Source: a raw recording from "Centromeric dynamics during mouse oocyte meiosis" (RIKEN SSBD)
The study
A collection of confocal time-lapses of mouse oocytes in meiosis, concerning SUMO, PIAS ligases, Sgo2 and PP2A at centromeres, and centromeric cohesion.

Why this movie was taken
It is one of several recordings of oocytes expressing a dominant-negative PIAS tethered to kinetochores by CENP-C, through a Rec8 fragment that is non-cleavable (nc) by its name; companion recordings use a fragment named as cleavable. Rec8 is a meiotic cohesin subunit that separase can cut. This file is taken to be a non-cleavable one, from its caption and "mut" in its name. Left panel: fluorescence, maximum projection of 10 planes 2.6 µm apart; green is mNeonGreen on the fusion, magenta is H2B-mCherry (chromosomes). Right panel: transmitted light, middle plane only. Field 30 µm, 0.119 µm per pixel; 147 frames about 6.02 min apart, 0 to 879 min. The stage at the first frame is not recorded. Field jumps are probably re-centring. Images are smoothed, with one fixed contrast per channel, so a weak channel may show mostly background; bleaching is uncorrected; 4 frames are missing and black. It was not chosen for what it shows and may be uneventful.
Question the movie was meant to answer (inferred): where is the tethered fusion over time, and how do the chromosomes behave during meiosis in its presence?

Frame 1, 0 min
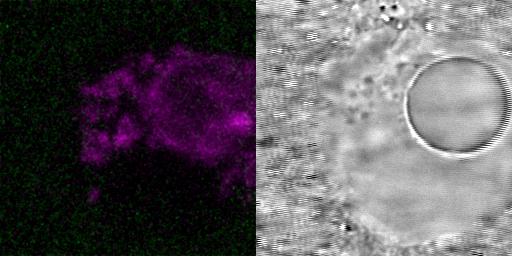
This mouse oocyte is still in prophase I arrest. Its germinal vesicle is intact: transmitted light shows a smooth nucleus about 20 µm across, set in granular cytoplasm and containing one large round nucleolus. H2B-mCherry shows chromatin draped over the nucleolus and extending in loose clumps toward the nuclear edge, with no separate condensed bivalents yet. Partial wrapping of the nucleolus suggests a nearly full-grown oocyte, though a projection cannot settle its chromatin configuration.

In normal meiosis I, the nuclear envelope breaks down, homologues condense as bivalents held by Rec8 cohesin distal to crossovers, and a spindle aligns them. Separase then cuts arm Rec8, while Sgo2-PP2A keeps centromeric Rec8 dephosphorylated and so uncut, holding sister chromatids together until meiosis II. Here CENP-C should carry a dominant-negative PIAS to kinetochores, testing whether local SUMO ligation matters there. The Rec8 piece probably serves as a separase-cut linker; the non-cleavable form would keep the PIAS mutant tethered through anaphase I.

The mNeonGreen fusion forms no recognisable centromeric foci. Its channel is faint everywhere but clearly dimmer in the nucleus than in the surrounding cytoplasm, as expected if some fusion has already been made and the envelope keeps most of it out; cytoplasmic autofluorescence could add to this difference. A little fusion at centromeres could still be too weak to detect.

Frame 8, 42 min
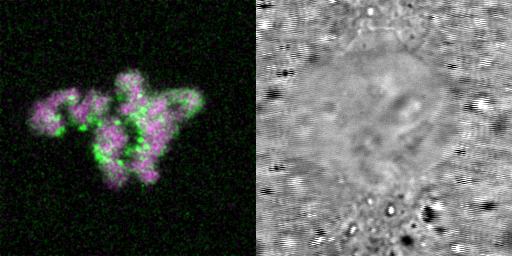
The oocyte has resumed meiosis and broken down its germinal vesicle. The nucleolus loses its sharp rim by 6 min, shrinks to a dark remnant by 12 min and is gone by 24 min, while the nuclear edge fades. CDK1 activation normally drives both steps. The chromatin leaves the vanishing nucleolus, draws together and condenses into thick lobes, probably bivalents still too crowded to count. A zone poor in organelles persists around them.

The mNeonGreen fusion stays dimmer in the nucleus than in the cytoplasm through 12 min. It is first seen on chromatin at 18 min, forms a few elongated patches by 24 min and many small foci by 42 min. These are probably kinetochores, with clustered centromeres separating as chromosomes individualise. Weaker fusion signal also spreads along the chromosome bodies, perhaps through DNA binding by PIAS or excess protein.

The gain starts just as the nucleus breaks down, so envelope loss probably admits cytoplasmic fusion. The signal keeps rising until about 42 min, more slowly than simple mixing would need, so binding to chromatin and CENP-C probably increases as well. The oocyte was probably already leaving arrest at 0 min.

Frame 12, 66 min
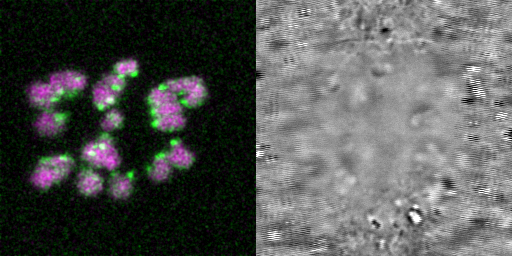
The oocyte has entered early prometaphase I: its condensed chromosomes separate and move outward. At 48 min most still form one connected mass. By 54 min it breaks into groups, and by 66 min about a dozen compact bodies surround a largely chromosome-free middle. Mouse oocytes have 20 bivalents, so several bodies must hold more than one or overlap in projection.

In other mouse oocytes, microtubules nucleated by acentriolar organising centres form a central ball after envelope breakdown, and chromosomes spread over its surface. That probably drives this dispersal too, although neither microtubules nor a spindle are visible here; loss of chromatin contacts during condensation could contribute.

The fusion now forms discrete foci at chromosome edges, many facing the cleared middle at 54–60 min, as expected if kinetochores engage central microtubules or retain earlier centromere clustering. Its weaker signal along the chromosome bodies declines relative to these foci. Tethered PIAS mutant has therefore not prevented chromosome individualisation, but this stage cannot test cohesin protection.

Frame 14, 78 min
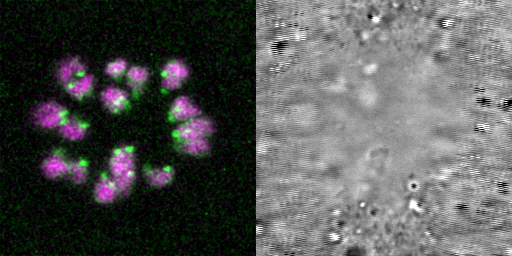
The bivalents continue to individualise in early prometaphase I and settle into a loose ring, while their outer spread stays near 20 µm, so the outward phase has slowed. The arched clump of several bivalents at 66 min splits into separate bodies by 78 min, and those remaining nearest the middle shift toward the periphery. About 15 bodies can now be told apart, still short of 20 because some overlap.

The fusion foci now mostly face the empty middle, with chromosome arms pointing outward. At least one curved body carries a focus near each end, both turned inward, as expected of a bivalent whose two homologous kinetochores lie along central microtubules and are not yet pulled to opposite poles. In other mouse oocytes, chromosomes adopt this arrangement on the microtubule ball and then form a prometaphase belt around the young spindle. This ring could be an early belt seen near its axis, though a projection cannot exclude a sparsely covered shell.

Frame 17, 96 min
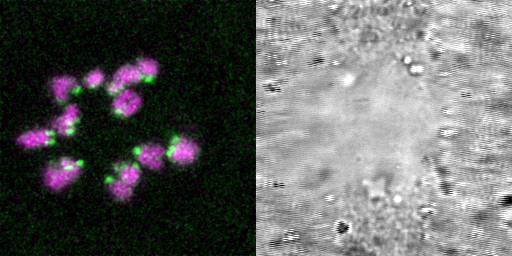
The oocyte stays in early prometaphase I: its bivalents rearrange around the central space but do not yet line up. Their overall spread stays near 20 µm, so net outward movement has stalled while individual chromosomes keep shifting and changing neighbours. A crowded cluster at 84 min resolves into separate bodies by 90–96 min, and the loose ring becomes two unequal arcs with a gap between them.

Only about 11 bodies are distinct at 96 min. Overlap explains part of this fall, and one dim body with a fusion focus fades out beside the gap between 84 and 96 min, probably leaving the imaged depth. The set therefore probably extends in depth, which favours a sparsely covered shell or tilted belt over a flat ring.

Most fusion foci still face inward. One body shows foci at opposite ends at 84 min, but this is not sustained, so stable biorientation is not evident. Kinetochores are probably making side-on, changeable microtubule contacts, as in other mouse oocytes at this stage.

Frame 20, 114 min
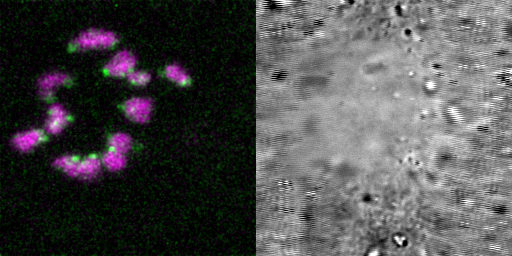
The oocyte remains in early prometaphase I, and its bivalents keep rearranging around the open centre without forming a plate. The set still spans about 20 µm, so its members reposition without net spreading. In the upper arc, one bivalent moves outward by 108 min and another swings out to the side, while the crowded lower group thins, its dimmest member fading after 102 min, probably out of the imaged depth. About ten bodies remain distinct, so this fall is no evidence of chromosome loss.

Kinetochore orientation now begins to vary. The bivalent at the side has two fusion foci together on its inner face at 102 min, but near opposite ends at 108 and 114 min. The outermost upper body lengthens and has fusion signal at both ends at 114 min. These may be first attempts to engage opposite poles, although rotation in projection could look the same. Most other foci still face inward, so the oocyte as a whole has not bioriented its bivalents.

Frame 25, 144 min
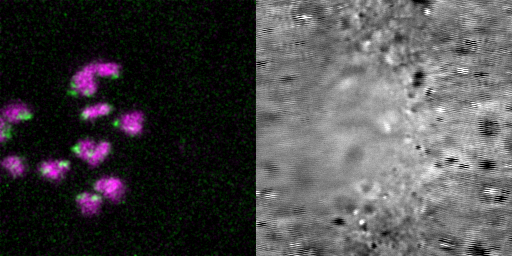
The oocyte remains in prometaphase I, but its bivalents no longer leave the centre empty. At 126 min a bivalent with fusion signal on both sides appears inside the ring, and by 138 min it lies beside another, with foci between them. Meanwhile, a body from the upper arc moves inward. Some may be sliding across the microtubule surface above or below the middle, which again suits a shell better than a flat ring. No plate forms.

Kinetochore attachments still look changeable. The side bivalent, with foci at both ends at 114 min, shows mainly one inward focus at 126–132 min, so that candidate biorientation did not last. By contrast, the inward-moving body, apparently the curved upper-left one, looks straighter and keeps fusion signal at both ends from 132 to 144 min, as early tension between homologues might produce; rotation could also explain this.

About 13 bodies are distinct at 132 min. By 144 min two outlying ones have faded, probably out of depth, and others reach the field edge, so the lower count is not chromosome loss.

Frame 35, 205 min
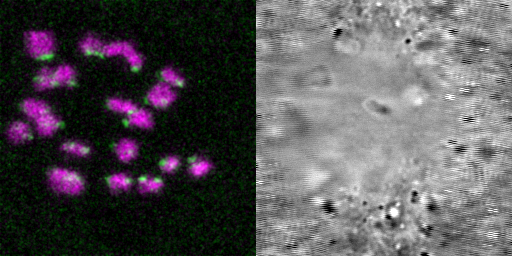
The oocyte remains in prometaphase I, and its bivalents still form no plate. About 18 bodies can be distinguished at 187 min, close to the expected 20, which supports the earlier view that the missing ones were overlapping or out of view. The set spreads and then starts to draw in: at 169–199 min it covers at least 29–31 µm along its longest direction, with some bodies at the field edge, against about 22 µm at 120 min, and by 205 min it is about 27 µm by 19 µm. An elongating microtubule array could have spread it, but since the spread is already reversing, a passing outward excursion of weakly held chromosomes is as likely; better capture of chromosomes in the field also contributes.

The fusion foci suggest two kinds of attachment. Many outer bivalents still point theirs inward, whereas several slender inner ones carry foci at both ends and often lie roughly along the set's long axis. The straight body noted at 144 min probably keeps this form through 169 min, then enters a crowd, so its biorientation remains tentative.

A central bivalent is also visible in the transmitted-light plane, so some may lie within the set, which weakens my purely surface-shell reading.

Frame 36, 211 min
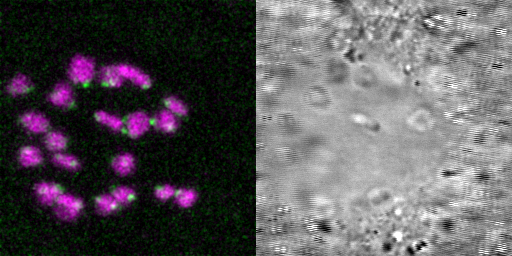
The oocyte remains in prometaphase I. Its bivalents change neighbours within 6 min and form no plate, but the set as a whole keeps drawing in, from about 27.5 to 26 µm along its longest direction. Allowing for the field shift, the left-hand group moves inward by roughly 2 µm, two lower bivalents draw together, and the large lower-left body resolves into two. Such uncoordinated movements suggest that kinetochores are still pulled by changing microtubule contacts rather than held by balanced forces from two poles.

About 20 bodies are now distinguishable, matching the expected number of bivalents. This gives no sign of widespread early separation of homologues, so arm cohesion probably holds with the PIAS mutant tethered.

The fusion still marks inward-facing kinetochores on upper bivalents. The slender central bivalent keeps its tilt but has only faint signal at its outer end; foci at its other end may belong to its neighbour, so biorientation remains uncertain. Transmitted light shows it in the same plane as bivalents at the rim, strengthening the case that some chromosomes lie inside the set.

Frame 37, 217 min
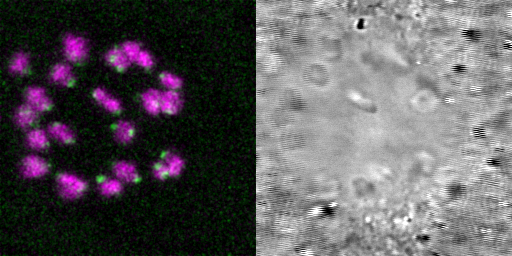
The oocyte remains in prometaphase I, with individual bivalents still travelling independently and no plate forming. Once the field shift is allowed for, the round bivalent beside the slender central one moves about 2 µm outward to join the right-hand pair. The isolated one below moves over 1 µm inward, and the two lower-left bodies come apart. Such opposite moves within 6 min point to unbalanced, changing kinetochore pulls. About 20 bodies remain, so homologues show no sign of widespread early separation.

With its neighbour gone, the slender bivalent keeps weak fusion signal at both ends and an unchanged tilt. This strengthens the case that it is stretched between opposing microtubule pulls, as in biorientation, but does not prove stable attachment. The inward-moving bivalent now shows foci on two opposite sides, either from newly opposed attachments or from simple rotation. The lower-right pair draws together, with several foci still facing inward, so attachment states remain mixed.

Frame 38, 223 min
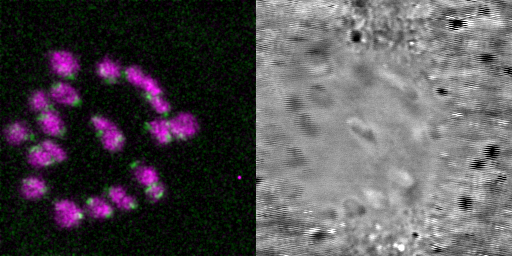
The oocyte remains in prometaphase I, but more bivalents now look stretched along a common direction, as opposing pulls from an emerging bipolar spindle could produce. Several separate bodies (one at upper left, one at the end of the right-hand arc and others along the lower edge) carry fusion foci near opposite ends. They tilt much as the slender central bivalent does. The spindle itself is unseen, and foci are still mixed elsewhere, so this is only a hint of biorientation.

Bivalents also keep moving independently. Once the field shift is allowed for, the round central one moves nearly 2 µm and now probably overlaps the slender one: the paired foci flanking the thickened end look like its own. Transmitted light still shows the slender body alone, so the two probably lie at different depths. The lower-right pair moves inward while the right-hand pair moves outward, and no plate forms. About 20 bodies remain, with no sign of widespread homologue separation.

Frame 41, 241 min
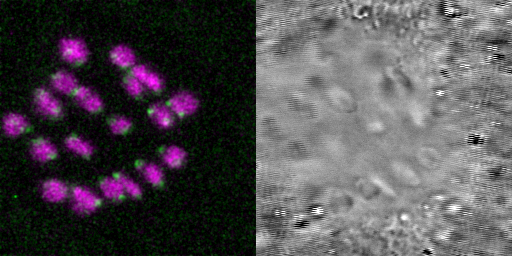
The oocyte remains in prometaphase I, but its bivalents increasingly share one orientation, which strengthens the hint of an emerging bipolar spindle. The slender central bivalent pulls clear of the round one by 229 min, supporting my view that they only overlapped. It then carries clear fusion foci at both ends, about 4.5–5 µm apart through 235 min, as homologous kinetochores pulled in opposite directions would. By 241 min it looks shorter and has slid roughly 2 µm along its own axis, so the pulls are probably still unbalanced; tilt could add to the shortening.

Two bivalents of the upper-right arc come to lie side by side by 229 min, also with this tilt, and transmitted light shows them nearly parallel. Several along the lower edge keep foci toward opposite ends. Meanwhile, one bivalent leaves the left group and moves inward.

No plate forms. About 19–20 bodies remain, so homologues still appear joined even where stretched, as expected if arm cohesion is intact.

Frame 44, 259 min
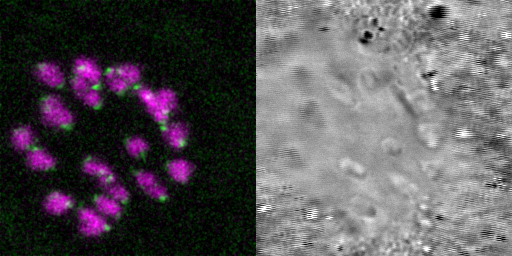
The oocyte remains in prometaphase I. Some bivalents now hold what look like lasting opposed attachments while others do not, as expected if kinetochore contacts are still being tested and corrected. In the lower-right arc, one bivalent keeps fusion foci near opposite ends from 241 to 259 min, about 3.5–4 µm apart and in the shared tilt, the best-sustained candidate for biorientation so far. A straight upper-right bivalent also stretches, with transmitted light showing it as a slender rod, although its lower focus may belong to its neighbour.

The slender bivalent that spanned the centre at 229–235 min probably stays stretched too. After its slide it lies beside the upper-left group, still elongated in the shared tilt at 247–253 min with a clear focus at its inner end and a probable one at the other, until crowding hides it at 259 min. The small bivalent now left near the centre is probably its former round neighbour. Its foci are only about 2 µm apart at 253 min, and by 259 min one focus is drawn into a short taper. A microtubule pull could draw out the taper, but so could movement during imaging.

The upper-left bivalents regroup peripherally, leaving the upper interior empty, and no plate forms. About 19 bodies remain, so homologues still appear joined.

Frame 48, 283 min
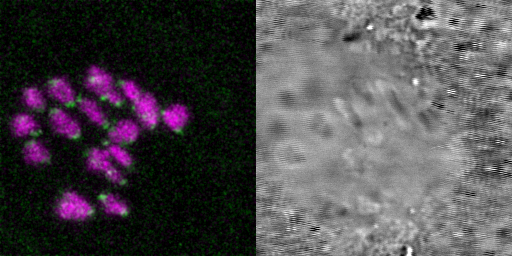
The oocyte is still in prometaphase I, but its bivalents are now orienting together, the strongest evidence so far for a functional bipolar spindle. By 265 min, slender bivalents from the upper rim lie in the formerly empty interior. One carries fusion foci near both ends, about 4 µm apart, from 271 to 283 min, and transmitted light shows parallel rods with the same tilt. It is probably the bivalent already stretched at 229–235 min, so its opposed attachment may have lasted the best part of an hour. The lower-right bivalent keeps its end foci through 277 min and shifts inward along its own axis, so its biorientation also looks durable.

The set also shortens along this shared axis, from roughly 19 to 16 µm between outermost bodies, while its width across the axis changes little. This is probably early congression toward the spindle middle, though rotation could contribute. It remains incomplete: by 283 min one right-hand bivalent has moved about 3 µm outward, probably pulled unevenly, and there is no plate.

The small central bivalent's taper is gone by 265 min, so it was brief. About 17–19 bodies remain distinct, with overlap, and stretched homologues stay joined.

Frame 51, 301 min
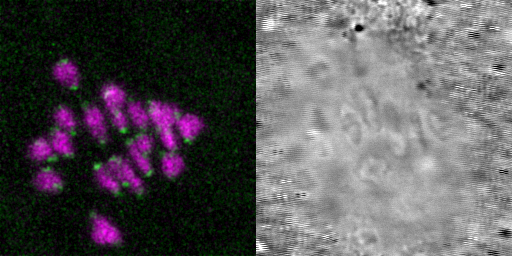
The oocyte is in late prometaphase I: more bivalents become stretched and line up side by side, which supports a working bipolar spindle, although congression remains incomplete. At 289–295 min several slender parallel bivalents form a staggered row across their shared axis, many with fusion foci at opposite ends. One pair of foci is about 4 µm apart at 289 min, and a similar stretched body is present at 301 min. Sustained opposing pulls on joined homologues would explain this.

The row does not settle into a plate. By 301 min the common tilt has turned roughly 10–15°, probably as the spindle rotates, and the two rods nearest the lower outlier have moved inward, leaving it isolated. The upper-left pair also splits, one bivalent moving outward and the other inward by 2–3 µm, so pulls there remain unbalanced. With these outliers the set spans about 18 µm along its axis, so the shortening I took as early congression was not sustained. About 18–19 bodies remain, with no sign of widespread homologue separation.

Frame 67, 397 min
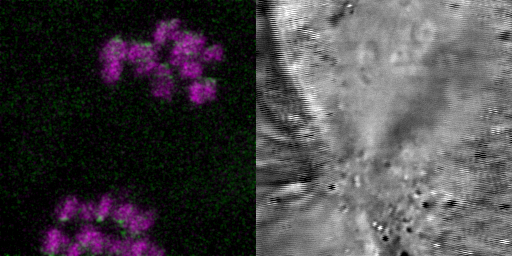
The oocyte completes congression and then enters anaphase I. The lower and upper outliers join the others by 367 min, and at 379 min the bivalents form a thick, bent band with fusion foci along both pole-facing sides. Fine parallel lines flanking it in transmitted light are probably spindle fibres. The band is still single at 385 min; by 391 min it has opened into two rows still joined at places, and by 397 min two chromosome sets lie about 20 µm apart, with no H2B between them.

Homologues therefore separate together and within about 12 min, so separase has presumably cut arm Rec8 and the tethered PIAS mutant did not block this. No chromosome visibly lags. Transmitted light shows cell edges converging between the sets, as in furrowing toward polar body extrusion.

The fusion remains on both sets, often on their pole-facing sides, as expected of kinetochores leading, although foci are somewhat dimmer than at metaphase, through bleaching, depth or some loss. Retention fits a non-cleavable linker but does not test it, since a companion oocyte with the fragment named as cleavable also keeps some foci at this step. Overlap in the upper set and cropping of the lower prevent counting, so centromeric cohesion between sisters cannot yet be judged.

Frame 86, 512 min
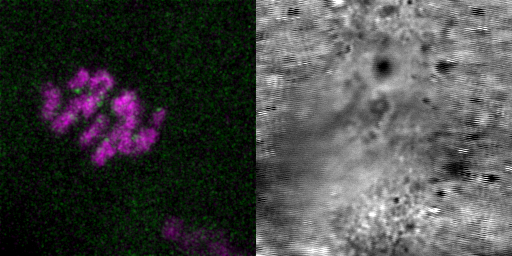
The oocyte leaves anaphase I and enters meiosis II without fully decondensing its chromosomes. By 415 min the visible set is a compact, bent bar about 12 µm long, with fusion foci along its convex edge, as expected of clustered kinetochores leading toward a pole. At 458 min it is a crowded ring, and by 476 min it opens to at least 15 µm with individual chromosomes apart, resembling prometaphase as a new spindle forms. By 494–512 min the chromosomes draw together into staggered, parallel rods, probably under spindle forces, but form no plate. The dimmer set about 16–18 µm away is probably polar-body chromatin.

The fusion gathers on the chromosomes between the divisions. Its signal over the compact bar roughly triples from 397 to 439 min, well beyond the gain from H2B compaction, and the foci recover to about their metaphase I strength. Both fall by 470 min as the chromosomes individualise, leaving weaker foci. Rise and fall coincide with the gap between the divisions, when CDK1 activity normally drops and returns, so mitotic phosphorylation probably limits chromatin binding by the fusion; steady bleaching cannot explain a rise. Retained foci fit the non-cleavable linker, but companion oocytes with the fragment named as cleavable also show foci at this stage.

At 476 min about 15–18 bodies are visible in a cropped view, some two-lobed. This looks more like joined sister chromatids than some 40 singles, so wholesale cohesion loss is unlikely. A few small outliers could be single chromatids or dyads seen end-on.

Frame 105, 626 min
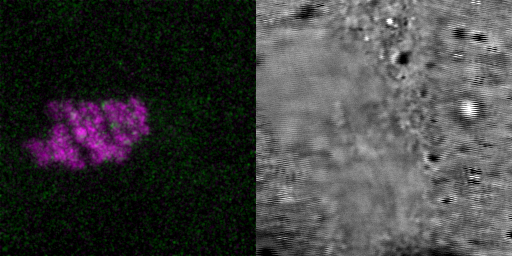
The oocyte advances through prometaphase II to a metaphase II-like plate. The gathering at 512 min did not last: by 530–548 min the chromosomes spread into about 16–18 countable bodies, and at 566 min a small outlier lies about 4 µm from its nearest neighbour. A small body stands apart again at 584–602 min, while the others congress from 590 min, and by 626 min they form a thick band about 14 by 8 µm with no separate outlier in view. Counted from individualisation near 470 min, alignment takes about two and a half hours, against 70 ± 20 min for chromosome congression in other mouse oocytes [PMC6680117], so attachment may be slow here. A smooth, organelle-poor zone between chromosomes and cell edge is probably spindle. At 530 min the dimmer chromatin lies beyond that edge, supporting its polar-body identity.

Alignment normally needs joined sisters pulled toward opposite poles, so most centromeric cohesion probably survived anaphase I despite the PIAS mutant. The small outlier carries at most about half the H2B of an average chromosome here, as a single chromatid or one of the smallest chromosomes would.

Fusion foci are weak throughout and fade only slightly, while a faint chromosome-wide signal holds steady, so some fusion probably stays bound; whether it still sits at kinetochores is uncertain.

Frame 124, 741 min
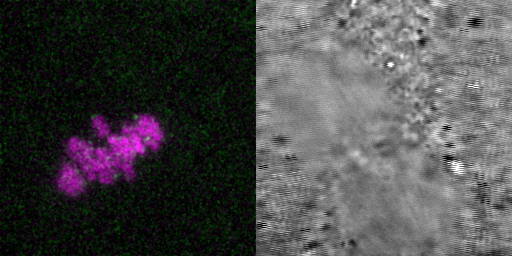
The oocyte keeps its metaphase II spindle but does not hold every chromosome at the plate. No anaphase II occurs over nearly two hours, as expected of the arrest in which Emi2 normally restrains APC/C. Organelle-poor zones on both sides of the chromosomes probably mark the two half-spindles.

Most chromosomes stay in a band about 14–15 µm long, but one small body, probably the same each time, travels toward the poles and back. It is 10–12 µm from the band's midline at 632–638 min and beside the band at 644 min. It projects again by 662 min, moves out from about 6 to 12 µm between 668 and 686 min, and returns to within 5 µm by 692 min. By 716 min a similar body is about 7 µm out on the opposite side, and it rejoins by 728 min. In other mouse eggs chromosomes at the metaphase II plate stay within about 2–3 µm of the equator [PMC6680117].

This body carries about half the H2B of an average chromosome here. A single chromatid, which cannot biorient, would be that size and be drawn first to one pole and then the other; in eggs with partly degraded Rec8, stray single chromatids also return to the equator and change sides [PMC9858517]. One of the smallest chromosomes with unstable attachment is the main alternative. Limited cohesion loss is therefore a serious possibility, while the persistent band argues against wholesale loss.

Fusion foci are barely above background, but a faint chromosome-wide signal stays constant. Chromatin of similar H2B brightness at 0–12 min had none, so some fusion probably remains bound.

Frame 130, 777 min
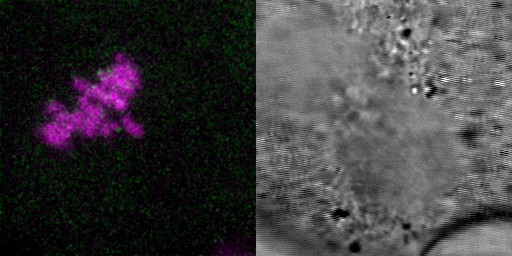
The oocyte remains in a metaphase II-like state, with no anaphase II, but individual chromosomes keep leaving the plate and returning. Most chromosomes hold a band about 13–14 µm long between two smooth half-spindle zones. On one side a chromosome starts to protrude by 759 min, reaches about 4–5 µm from the band's midline at 771 min, and is back against the band by 777 min. On the opposite side a slender rod stands clear at 759 min and again at 777 min, probably the same chromosome. Some of these bodies point across the band, along the likely spindle axis, so kinetochore microtubules probably pull them back and forth.

The body that protrudes at 771 min carries more than the average H2B per chromosome, so it is probably a whole chromosome, or two overlapping, with joined sisters and an unstable or one-sided attachment. Single chromatids could still explain smaller strays, so limited centromeric cohesion loss remains possible, but not wholesale loss.

Faint fusion specks lie near the outer tip of one protruding body at 741, 753 and 765 min. They are no brighter than many other specks in the band and only about as bright as the strongest background ones, so they are at most a weak hint that a kinetochore leads poleward. The fainter chromosome-wide signal is unchanged.

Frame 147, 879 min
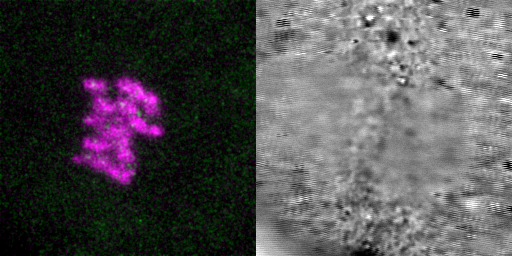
The oocyte holds metaphase II to the end of the recording without entering anaphase II, but some chromosomes still fail to stay at the plate. The band turns by roughly 40° between 777 and 813 min, and the smooth half-spindle zones end up on either side of it, so the spindle or the whole oocyte has probably rotated.

One rod, probably the same chromosome throughout, makes repeated excursions on one side. It stands clear at 795 and 807 min, touches the band at 813 min, is about 6 µm from the midline at 843 min and again at 867–873 min, and lies against the band at 879 min. A dimmer body on the opposite side at 813 min is no longer separate by 831 min. Many other chromosomes lie across the ragged band, along the likely spindle axis. Kinetochore pulling is probably continuous and sometimes unbalanced.

Mostly joined sisters would explain the surviving band. The wandering rod carries roughly four fifths of the average H2B per chromosome and never crosses the plate, so it is more likely a whole chromosome held mainly from one side than a single chromatid, although a large single chromatid is not excluded. Fusion signal is limited to faint specks and a weak chromosome-wide haze, with no sustained focus at that rod's outer tip.

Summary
At 0 min this oocyte has an intact germinal vesicle. It resumes meiosis at once: the nucleolus is gone by 24 min, and the chromatin condenses. In early prometaphase I the bivalents individualise and spread around an open centre by 66–114 min, probably over a microtubule ball. They then move independently for hours, and opposed fusion foci appear and disappear, as expected when kinetochore attachments are tested and corrected. The set spreads to about 30 µm near 193 min and draws in again. From about 223 min more bivalents stretch along a shared direction, one probably staying stretched from 229 to 283 min; this is consistent with an emerging bipolar spindle, which is largely inferred. The last outliers congress by 367 min. Homologues start to separate between 385 and 391 min and the two sets are about 20 µm apart at 397 min, presumably because separase cuts arm Rec8. The cell edges converge as in polar body extrusion.

The chromosomes stay condensed, individualise again by 476 min and form a metaphase II-like plate by 626 min. Most hold it until 879 min without anaphase II, as in normal arrest, although individual chromosomes keep leaving the plate.

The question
The movie answers partly. The fusion is weaker in the nucleus than in the cytoplasm at first, reaches chromatin from 18 min and forms foci, probably kinetochores, through meiosis I (114 and 223 min). Foci remain on both chromosome sets at 397 min. The fusion then gathers more strongly on the compact chromosomes until about 451 min and drops by 470 min. In meiosis II foci are weak, but a faint chromosome-wide signal stays steady to 879 min. Retention fits a non-cleavable tether but does not prove it: two companion recordings named as cleavable also show foci after anaphase I.

In its presence, bivalents congress, homologues separate and most chromosomes align again. Wholesale loss of centromeric cohesion is therefore unlikely, but one small stray body behaves as a single chromatid could. In another non-cleavable companion many small bodies scatter in meiosis II, whereas plates in two cleavable ones stay tidier. These few oocytes suggest, but cannot establish, that a retained PIAS mutant weakens cohesion or attachment.

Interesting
1. Chromosomes leave the metaphase II plate repeatedly (632–879 min). One small body, with about half the average H2B, goes 10–12 µm out twice and a similar one appears on the opposite side at 716 min, as a single chromatid might; a small chromosome with unstable attachment is the alternative. A later rod looks more like a whole chromosome. The excursions are clear; their cause is not. Chromosome spreads with centromere staining, cold-stable microtubule imaging and matched controls would distinguish these explanations.

2. The fusion appears on chromatin at nuclear breakdown, and in a companion oocyte that breaks down later it appears later. Envelope loss probably admits cytoplasmic protein, though binding may rise too. The timing is fairly certain, the mechanism less so. Fusion intensity could be followed in oocytes held in prophase arrest, then released, and compared with CENP-C alone.

3. Fusion on chromosomes roughly triples between the two divisions and falls again at prometaphase II, more than H2B compaction explains. Binding may follow CDK1 activity, which is a guess; gradual bleaching cannot produce the rise. Comparing fusion recovery after photobleaching in interkinesis and metaphase, with and without a CDK1 inhibitor, would test it.

